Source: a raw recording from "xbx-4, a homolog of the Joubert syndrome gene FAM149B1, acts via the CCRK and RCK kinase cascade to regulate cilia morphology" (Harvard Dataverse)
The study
The authors study XBX-4, the worm homolog of the Joubert syndrome protein FAM149B1, in sensory cilia of live C. elegans. They film GFP-tagged XBX-4 in AWA, amphid and phasmid cilia, in wild type and in mutants of dyf-18, which encodes the worm CCRK kinase.

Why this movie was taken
It is one of many recordings collected to make kymographs and measure particle velocities. All were deposited, including those filed as not moving or discarded, so movement should not be assumed. This one is a wild-type head, imaged at the cilia of the AWA olfactory neuron. Grey is XBX-4::GFP, expressed from a gpa-4-derived promoter (inferred from the file name); dendrites and tissue autofluorescence may also appear. Single focal plane, one channel (488 nm), 210 frames about 0.301 s apart, 0 to 62.9 s; 512 x 512 px, 0.133 µm per pixel (field about 68 µm). No stimulus is recorded; age, immobilisation and body orientation are unknown. Light smoothing, fixed contrast with gamma 0.58, brightest spots may clip, no bleach correction. The stack was probably motion-aligned: shifting black edges and whole-image jumps or rotations can be artefacts.

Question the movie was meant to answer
Where is XBX-4::GFP in wild-type AWA cilia, and does any of it move along them, and if so how fast?

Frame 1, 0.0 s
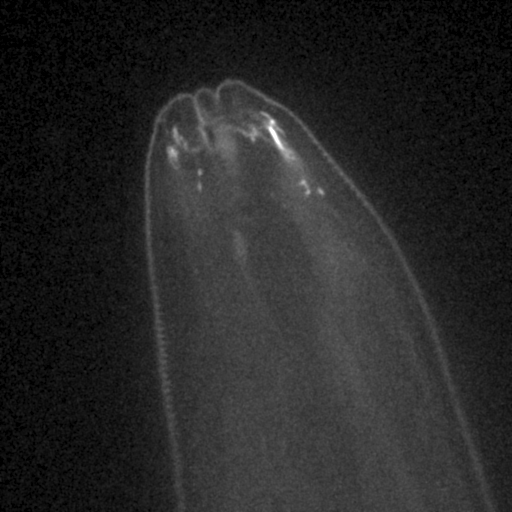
This is the nose of a living *C. elegans*, where the two AWA olfactory neurons, one per side, end in sensory cilia. Each dendrite runs forward from a cell body behind the field and ends in a cilium, which in other work has a short stalk that fans into fine branches within the amphid sheath glia. Kinesin-2 motors carry intraflagellar transport (IFT) trains toward the tips and dynein returns them, supplying and removing ciliary components. Whether XBX-4 travels this way is the question here. Its link to the kinase DYF-18/CCRK makes that interesting, since CCRK-family kinases help control cilium length and IFT.

At the start, XBX-4::GFP is strongly concentrated in one cilium, as a rod about 3–4 µm long, probably the AWA stalk. Thinner, weaker processes continue from its front end toward the lips and the mouth, probably distal branches. The opposite side holds dimmer, broken patches, consistent with the partner cilium crossing the focal plane only in part. Small puncta behind both cilia could be dendritic cargo or autofluorescence; the cuticle outline and lining of the mouth are probably autofluorescent. The enrichment shows where XBX-4 sits, but one frame cannot separate a stationary pool from moving trains.

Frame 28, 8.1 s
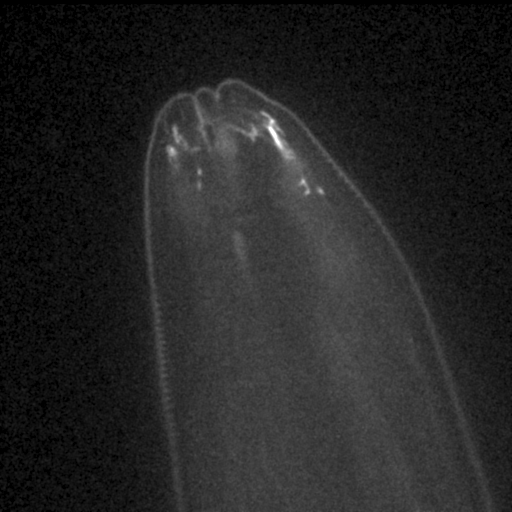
Across these eight seconds the AWA cilia keep XBX-4::GFP in essentially the same places: the stalk-like rod stays strongly loaded, and the weaker processes toward the mouth keep their layout. This favours a large resident pool, perhaps bound to the axoneme or ciliary membrane, but a steady average could also hide continuous exchange. In other *C. elegans* cilia, IFT trains move at roughly 0.5–1.2 µm/s, so one could cross this rod in about 3–8 s. I cannot follow a discrete particle doing so, though the rod may be clipped at its brightest, masking modest trains.

The puncta behind both cilia also hold position, which makes actively moving dendritic cargo unlikely here; paused vesicles or autofluorescent granules fit better. One curved process toward the mouth looks sharper, and the partner cilium's patches change shape slightly, probably because the head shifted a little through focus rather than because the branches grew.

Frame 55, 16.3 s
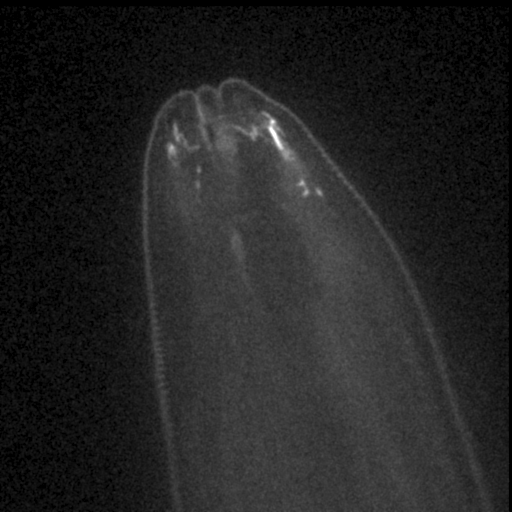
The AWA cilia hold XBX-4::GFP in the same pattern for another eight seconds, although the worm moves them. From about 8.4 to 11 s the nose bends sideways by roughly 2° while the trunk keeps its orientation, then it relaxes part of the way. Head muscles, perhaps incompletely immobilised, are the likely cause. The cilia and puncta turn with the nose as a unit, so this displacement is movement of the animal rather than transport.

The rod keeps its length, its sharp front and its dimmer rear, and the weaker processes neither extend nor retract. This argues against net loading or emptying of the cilium, and fits XBX-4 that is either retained or replaced as fast as it leaves. A train at typical worm IFT speeds would advance about 0.15–0.35 µm between successive images; I find no spot making such steps, though small trains could be lost against so strong a pool.

The puncta keep their spacing to one another and to the cilia, while the partner's front punctum dims by about a fifth, more than the tissue haze does, so focus probably contributes. Clusters lie a few micrometres behind the cilium on both sides, so a paired structure, perhaps XBX-4 held near the ciliary base or dendrite end, deserves as much weight as paused vesicles or autofluorescent granules.

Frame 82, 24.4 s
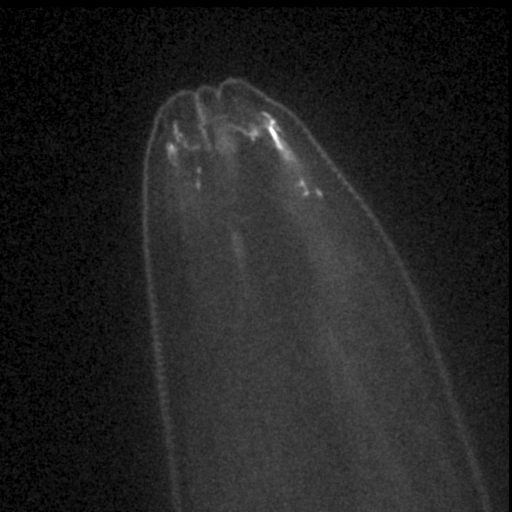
The AWA cilia still hold XBX-4::GFP in the same compartments, with no sign of net delivery or removal over these eight seconds. The stalk-like rod now looks softer and dimmer toward its rear, while the process at its front and the one curving toward the mouth look crisper. XBX-4 shifting forward could produce that, but autofluorescent structures change too: the lining near the mouth sharpens and the texture of the cuticle alters. A slight tilt of the head through the focal plane is therefore the likelier cause.

The partner cilium keeps its forked pattern, and the paired puncta behind it vary in brightness without advancing or retreating. The cluster behind the bright cilium also keeps its arrangement. Staying in place for about 24 s makes anchored XBX-4 near the ciliary base or autofluorescent granules likelier than vesicles in transit. Any IFT-borne XBX-4 remains unresolved against the resident pool.

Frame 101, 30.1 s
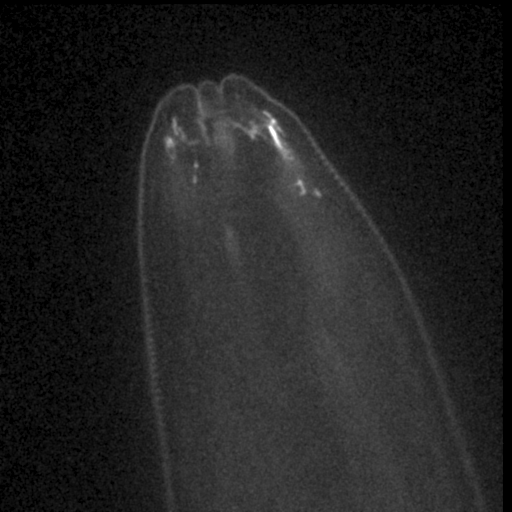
The AWA cilia still hold XBX-4::GFP in a stable distribution, now for about 30 s. The most useful evidence comes from the weaker processes, where a moving train would have less resident signal to hide in. At typical worm IFT speeds, a train would advance roughly 0.5–1 µm each second, yet I see no discrete spot progressing along the process curving toward the mouth or through the partner cilium's fork. This weakens the case for large, bright XBX-4 trains there, but faint or out-of-focus trains could still be missed. The rod's rear looks slightly beaded, without a bead that advances consistently.

From about 29 s the nose begins to bend sideways again, by about 2° before the interval ends. The trunk keeps its orientation, so this is a bend of the head on the body rather than a turn of the whole image, and the cilia and puncta go with it. The puncta behind both cilia flicker in relative brightness but keep their arrangement, as expected of structures fixed in the tissue.

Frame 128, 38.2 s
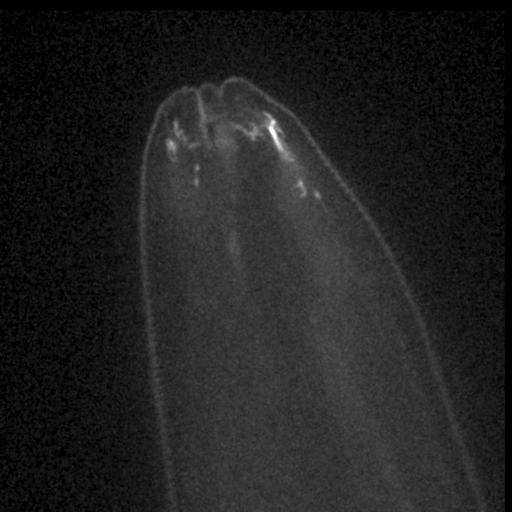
The AWA cilia keep their XBX-4::GFP distribution through 38 s, with no change in branch layout. The nose continues the sideways bend it had just begun, reaching about 5° from its starting direction near 32 s, then relaxes by about 1°. The outermost punctum behind the bright cilium dims sharply at the peak of the bend and partly recovers afterwards, so bending evidently also tips structures out of the focal plane.

The rod's front now looks more continuous with the short process ahead of it, while its rear remains dim. XBX-4 moving forward could join them this way, but no spot crosses the junction in successive images. The partner cilium's rear patch also broadens, and a small focus change explains both better.

By now the rod and the unlabelled-looking tissue haze have each lost roughly a fifth to a quarter of their brightness since the start. A decline shared by cilium and surroundings suggests photobleaching rather than export of XBX-4.

The two puncta behind the partner cilium stay about 2 µm apart. Independently moving dendritic vesicles, which in other neurons often travel near 1 µm/s, would soon change that spacing, so these look anchored in the tissue. Retention remains the simplest reading, but steady exchange by IFT is not excluded.

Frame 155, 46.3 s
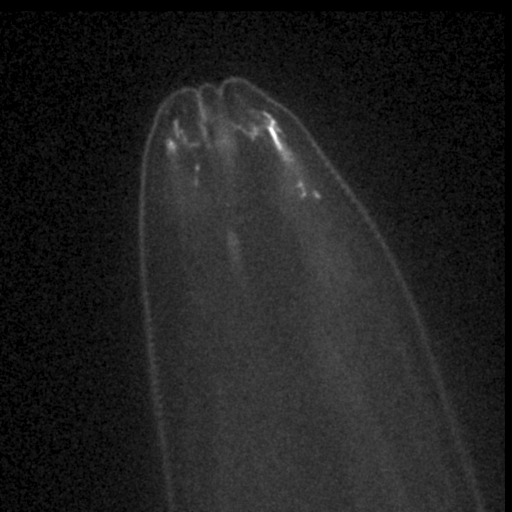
The AWA cilia still hold XBX-4::GFP in the same compartments at 46 s, with no net filling, emptying or change in branching that I can separate from focus. The hooked process ahead of the rod now shows more of its curve toward the mouth, while the neighbouring zigzag process and the partner cilium's rear patch fade. Redistribution of XBX-4 between branches could do this, but the midline tissue behind the mouth also brightens and the body outline shifts slightly, so the head has probably tilted a little through the focal plane.

The puncta behind the partner cilium dim but keep their spacing, and the cluster behind the bright cilium keeps its arrangement, again as expected of anchored structures. Some dimming could also be bleaching.

A stable pattern shows that XBX-4's location is maintained, not how. Individual molecules could stay bound or be steadily exchanged by diffusion or IFT; photobleaching one segment and watching recovery would distinguish retention from exchange.

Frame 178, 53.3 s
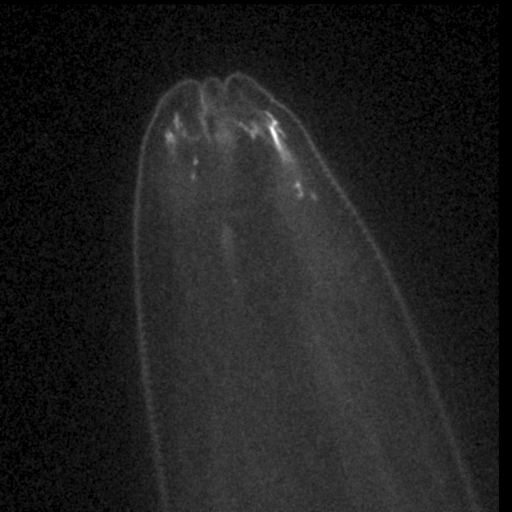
The AWA cilia still keep XBX-4::GFP in the same compartments after 53 s: the stalk-like rod stays strongly loaded, and the zigzag process toward the mouth and the partner cilium's fork keep their layout. No spot advances from the rod into the branches, so the balance between retention and exchange stays unresolved.

The main event is a third and larger bend of the nose. From about 51 s it swings a further 3–4° in the same sideways direction while the trunk keeps its orientation, probably from contraction of head muscles. As it swings, the partner cilium's rear patch and its link toward the midline lose about a fifth to a third of their signal, and the outermost punctum behind the bright cilium loses nearly half. The tissue haze falls only slightly over the same seconds. Structures on both sides fading together with the bend are better explained by tilt through focus than by XBX-4 moving between branches.

The partner's two puncta change little by comparison and keep their roughly 2 µm spacing. Both groups turn with the nose, as expected of structures fixed in the tissue, though whether they are XBX-4 or autofluorescence is still open.

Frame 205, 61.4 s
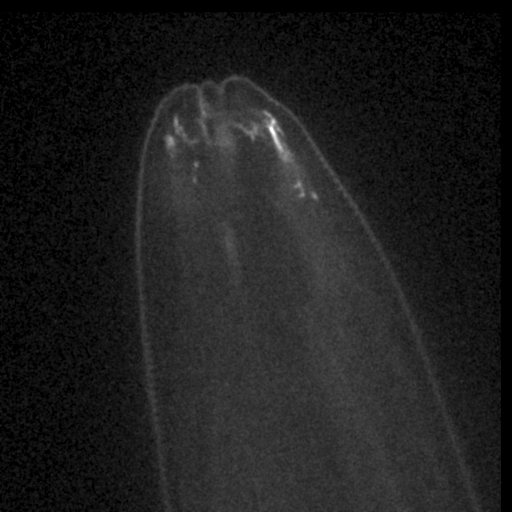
The AWA cilia end this minute much as they began, with XBX-4::GFP concentrated in the stalk-like rod and weaker in the branches. The nose reaches its greatest bend, about 8° from where it started, near 54 s and then relaxes by about 2°. As it relaxes, the partner cilium's thin link toward the midline returns along its earlier curved path, and the outermost punctum behind the bright cilium brightens by more than half. Both reappear in place, without a spot leading the signal outward, so they are probably existing structures coming back into focus rather than growing or refilling. Recovery also shows that the punctum's fading was focus, not lost protein or bleaching.

The zigzag process ahead of the rod keeps its path toward the mouth but dims, as do the rod and the rear punctum of the partner's pair, while the front one holds steady. Opposite changes in different structures at the same moment again fit a plane cutting the tilted head differently, on top of slow bleaching. Each set of puncta keeps its spacing.

The movie so far supports a stable ciliary enrichment of XBX-4, and no spot travels along a branch in these eight seconds from which a velocity could be taken.

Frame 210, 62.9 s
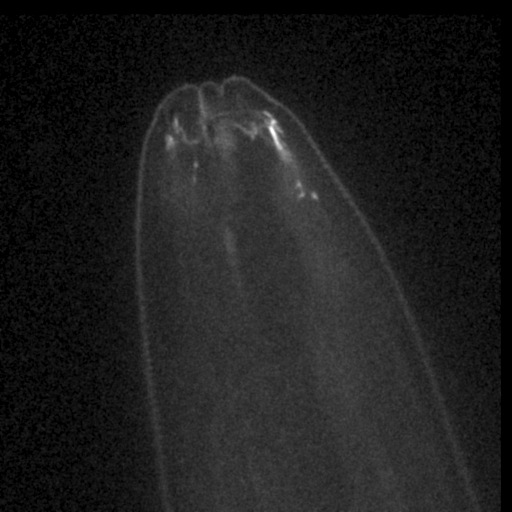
The AWA cilia keep XBX-4::GFP in the same compartments to the end. At typical worm IFT speeds a train would advance about 0.15–0.35 µm between successive images, and no spot makes such steps in the rod, the zigzag process or the partner's fork. Faint trains, or trains hidden by the clipped front of the rod, remain possible.

A thin arc between the mouth and the rod's front looks clearer in the last image. The half nearest the mouth joins the mouth lining, so it is probably autofluorescent lining or a fold. Only the weak stretch between that half and the rod gains contrast, along its whole length and without a leading edge, which fits tissue coming into focus rather than XBX-4 filling a branch. The rear punctum of the partner's pair stays faint without moving.

A mostly resident ciliary pool remains the simplest reading, and I still cannot assign a velocity.

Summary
The AWA olfactory neurons, one on each side of the nose, end in branched cilia. In other work, kinesin-2 carries IFT trains toward the tips and dynein returns them, and IFT has been filmed in the AWA stalk itself (PMC11593760). Here XBX-4::GFP stays concentrated in one rod 3–4 µm long, probably the stalk, with less in thin processes reaching toward the mouth and in the partner cilium. That pattern is present at 0.0 s and recognisable at 16.3, 38.2, 53.3 and 62.9 s, with no clear growth or retraction. The rod, the partner's patch and the general tissue haze each lose about 30% of their brightness over the minute. Because the decline is shared, it is probably photobleaching rather than XBX-4 leaving the cilium.

What moves visibly is the animal. The nose bends sideways on a trunk that keeps its orientation, in three quick steps beginning near 8.4, 29 and 51 s, each followed by partial relaxation. It ends about 6° from its starting direction after a peak near 8°. Head muscles are the likely cause. The cilia turn with the nose, and the outermost punctum behind the bright cilium fades and recovers around the later bends; the partner's curved link does so around the last. These changes are therefore best read as tilt through focus. Puncta behind both cilia keep their arrangement, suggesting anchored structures rather than travelling vesicles.

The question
The movie answers the question partly. XBX-4::GFP is in AWA cilia, most strongly in the stalk-like rod and more weakly in apparent branches; the frames at 0.0, 16.3, 38.2 and 62.9 s show this best. The puncta behind the cilia cannot be assigned to XBX-4 with confidence.

No directional movement is resolved, so I assign no velocity. With the head's bending removed and every image used, no spot progresses along the rod, the zigzag process or the partner's fork and patch. A weak forward bias along the rod is not retained once bends, focus changes and brightness outliers are discounted. Simulated regular trains at 0.7 µm/s, each carrying about a tenth of the local signal, would have stood out; rarer or fainter trains, trains out of focus, and trains in the clipped front of the rod would not. This is not evidence that XBX-4 is immobile. In AWA cilia the receptor ODR-10 regains about 35% of its bleached signal in 40 s, less without the IFT protein OSM-6 (PMC11593760), so a steady pattern can coexist with exchange.

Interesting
1. XBX-4 is much brighter in the rod than in the branches. It could be held in a stalk domain, or the stalk may simply contain more membrane and axoneme within focus. The brightness difference is clear, and clipping understates it; retention is only moderately likely. Compare it with a membrane or tubulin marker in unsaturated z-stacks, then bleach part of the rod and measure recovery.

2. Puncta sit roughly 3–5 µm behind the ciliary signal on both sides. Another wild-type head in the same dataset has puncta about 4 µm behind its rod, which favours a regular anatomical structure over chance vesicles, although two side-view heads do not show them clearly. They could be XBX-4 near a ciliary base or dendrite ending, or autofluorescence. Their fixed arrangement is fairly certain, their identity is not. Image a GFP-free strain, and co-label transition-zone and AWA dendrite markers.

3. Thin curved processes reach toward the midline from both sides. In other work AWA branches spread into neighbouring dorsal and ventral lips (PMC3965213), so the zigzag process and the partner's link may be branches carrying XBX-4 far from the stalk. The fainter arc beside the mouth joins the mouth lining and is present from the first seconds, so it is more likely autofluorescent. Confidence is moderate for the branches and low for the arc's identity. An AWA membrane marker in three dimensions would distinguish these.

